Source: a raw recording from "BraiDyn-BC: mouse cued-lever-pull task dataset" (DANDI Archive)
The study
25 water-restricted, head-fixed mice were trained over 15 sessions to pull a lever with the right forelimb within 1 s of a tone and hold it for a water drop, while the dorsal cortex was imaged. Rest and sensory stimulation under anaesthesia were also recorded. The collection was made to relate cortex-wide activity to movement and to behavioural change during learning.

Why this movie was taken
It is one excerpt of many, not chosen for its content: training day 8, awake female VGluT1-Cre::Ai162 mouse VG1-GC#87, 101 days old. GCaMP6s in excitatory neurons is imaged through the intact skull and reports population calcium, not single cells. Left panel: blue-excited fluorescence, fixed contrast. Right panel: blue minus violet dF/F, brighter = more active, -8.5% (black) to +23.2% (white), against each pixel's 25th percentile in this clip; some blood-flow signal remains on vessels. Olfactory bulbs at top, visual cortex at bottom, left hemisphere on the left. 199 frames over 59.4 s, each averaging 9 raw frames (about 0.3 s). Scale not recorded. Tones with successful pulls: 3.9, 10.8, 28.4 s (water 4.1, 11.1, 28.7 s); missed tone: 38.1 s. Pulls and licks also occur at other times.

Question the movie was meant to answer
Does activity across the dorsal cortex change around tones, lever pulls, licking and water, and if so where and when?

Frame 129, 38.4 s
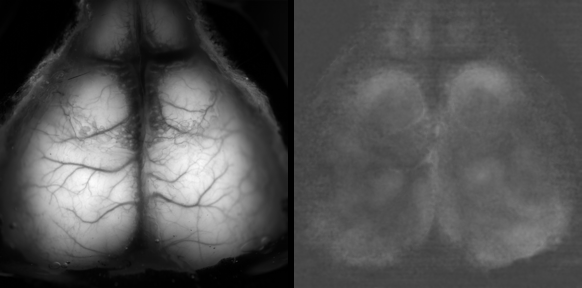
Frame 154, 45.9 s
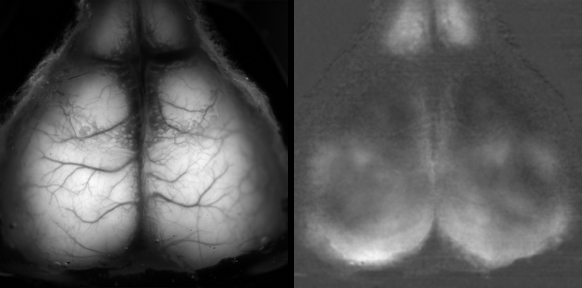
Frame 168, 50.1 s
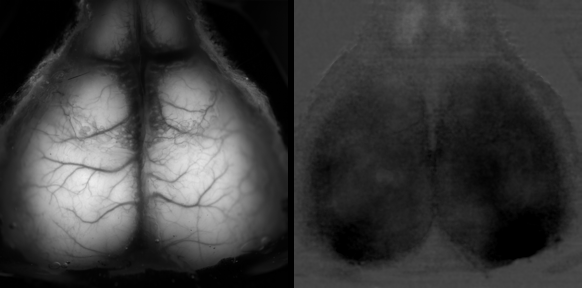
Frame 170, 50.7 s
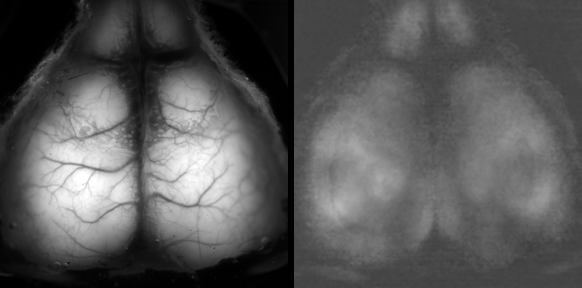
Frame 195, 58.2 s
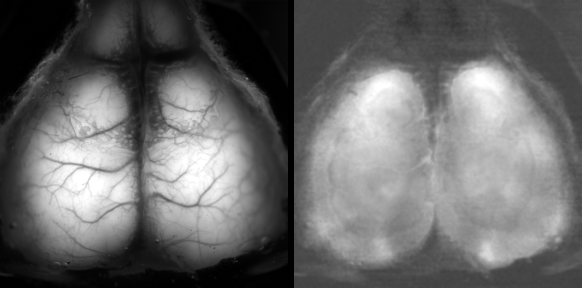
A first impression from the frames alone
Visual cortex stays strongly active for over 1 s while sensorimotor cortex falls and then partly reactivates. Seen: at 45.9 s the posterior rim dominates, brighter on the left. At 47.4 s it is still very bright while frontal cortex has switched on and limb cortex remains dark. The notes place the lowest load-sensor movement here. It persists through two opposite sensorimotor states, so one travelling wave does not explain it. Inference: eye movement, changed visual input or a quiet but aroused state.

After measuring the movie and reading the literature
Visual cortex stays active while movement areas quieten
In one event in one mouse working in the dark, visual areas on both sides of the brain stayed strongly active for about two and a half seconds, starting as a bout of pulling and licking ended, while movement and touch areas fell quiet and then switched back on with the next bout.

The cause is untested: the eye video that could show pupil, saccades and blinks was not available. What can be said is that the event is real, occurs once in this clip, and looks like a strong case of ordinary ongoing activity.

Between 45.6 and 48.3 s visual cortex on both sides rises from about -6% to 21% and stays above half-maximum for 2.4-2.7 s. Limb and frontal cortex drop from 3-12% to -4 to -7%, then frontal cortex returns to 6-7% while limb cortex lags. Relative to anterior cortex the visual signal is 6.8 SD too high, against at most 3.5 SD elsewhere in the minute.

Processing does not create it. Uncorrected blue fluorescence rises about 16%, background is flat, and implied violet falls; subtraction adds about 5 points. The image shifts by 0.16 px just then, but a larger shift would change these regions by about 1%. A fixed baseline cannot make a time course; averaging hides order below 0.3 s.

The mouse stops licking at 45.4 s and restarts at 47.4-47.5 s. The quiet sensorimotor phase lies in that gap and the frontal return comes just before or with the next pull. The two sensorimotor states are thus plausibly movement off and on, with a slower visual event across both. But the visual rise began partly before licking stopped, and only 1 of 12 bout ends in the clip was followed by contrast above 10 points (circular-shift p = 0.25). Nor does the load sensor predict it. A pause is the setting, not a shown cause.

Visual-high, sensorimotor-low frames appear in 5 of 5 other clips, for 0.3-0.9 s. Of 11 high-contrast runs in six clips, only this one exceeds 1.2 s (2.1 s). By a stricter rule it lasts 0.9 s, no longer than two others, so its duration depends on the criterion. Similar maps in the same mouse are no better than expected for any moment of the clip, and the spatial modes fit it as well as the median window: the map is ordinary.

Changed visual input is unlikely given darkness and an eye shield. Saccades can drive V1 without the retina, and arousal is possible; neither was measured.

The source paper does not describe this in the passages read. The nearest opened work reports large bilateral ongoing fluctuations reaching visually evoked size in visual cortex (PMC6510533); occipital activity opposed to motor cortex is known from REM sleep (PMC9653484). What remains new is the size and length of one event, worth checking against the eye videos of other sessions.

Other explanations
1. Saccade or eye-position signal of non-retinal origin: about 0.25 as the trigger (compatible with the main explanation). For: V1 responds to saccades in TTX-blinded mice (PMC9534749). Against (inference): a single saccade response would be shorter than 2.4-2.7 s unless repeated. Untested.
2. Arousal change or quiet-aroused state: about 0.3 as a contributor. For: lowest load-sensor bin of the clip (0.2, 46-48 s). Against: the next-lowest bin (0.3) has contrast 0.4; load and contrast do not correlate (rho -0.18; -0.07 without the event); visual signal correlates positively with load (rho 0.41 here; 0.42-0.79 in 4 of 5 other clips, 0.06 in the fifth). Pupil untested.
3. Change in visual input: about 0.1. Against: darkness and eye shield; stray light not excluded.
4. Brief REM-like sleep: about 0.03. Licks end at 45.4 s and restart at 47.5 s; no EEG.
5. Blood-flow or subtraction artefact as main cause: about 0.03. Uncorrected blue rises about 16%.
6. Motion at the cortical rim: about 0.02. Predicted effect about 1%. The 0.16 px shift may mean a small posture change, so 'immobile' is unsafe.
7. Light leak into the camera: <0.02. Background flat, implied violet falls.
8. Epileptiform event: about 0.02. The paper reports no aberrant short, large events; this one is slow.
9. One travelling wave: unlikely. Visual cortex stays up while anterior cortex goes down and up; no wave model was fitted.

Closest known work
Nearest: PMC6510533 (opened, passages). Same: ongoing activity without stimulus or overt behaviour is largely bilateral, and in visual area PM often as large as visually evoked responses. Differs: no visual-up, sensorimotor-down event in the passages read; visual task. What is left as new is only the size and length of one such separation, around a movement pause in darkness.
PMC9653484 (opened, passages): visual and retrosplenial cortex modulated opposite to motor cortex over sleep and wake; V1 transients with a constricted pupil. Differs: visual dominance is in REM sleep.
PMC9534749 (opened, passages): V1 saccade responses in TTX-blinded mice. Differs: spike recordings, no whole-cortex map.
PMC10506534 (opened, passages): saccade-responsive cells across mouse visual areas. Differs: cellular, lit screen.
PMC5883328 (opened, passages): arousal depolarises then hyperpolarises V1, only hyperpolarises S1. Differs: running and pupil, voltage.
PMC9671502 (opened, passages): self-initiated lever pulls; visual cortex decodes upcoming pulls latest. Differs: analysis around pulls.
Mohajerani 2013 and Vanni 2017 were seen only in a reference list, not opened; leads only.

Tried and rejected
- Bout end as trigger: 1 of 12, circular-shift p = 0.25; aligned medians in 5 clips show no consistent rise.
- Map correlation as proof of a specific recurring state: withdrawn, not above template null.
- Low-dimensional fit as evidence of a special state: equals the median window.
- Stillness as cause: load bins do not predict contrast.
- Blood flow, motion, camera leak, saturation, duplicated frames: none accounts for it.
- Generic visual/sensorimotor anticorrelation: rejected; positive in 6 of 6 clips (r 0.26-0.88; 0.57 here, 0.76 without the event).
- Searches cover PMC titles and abstracts only and were mostly off-target, so a published match could be missed.

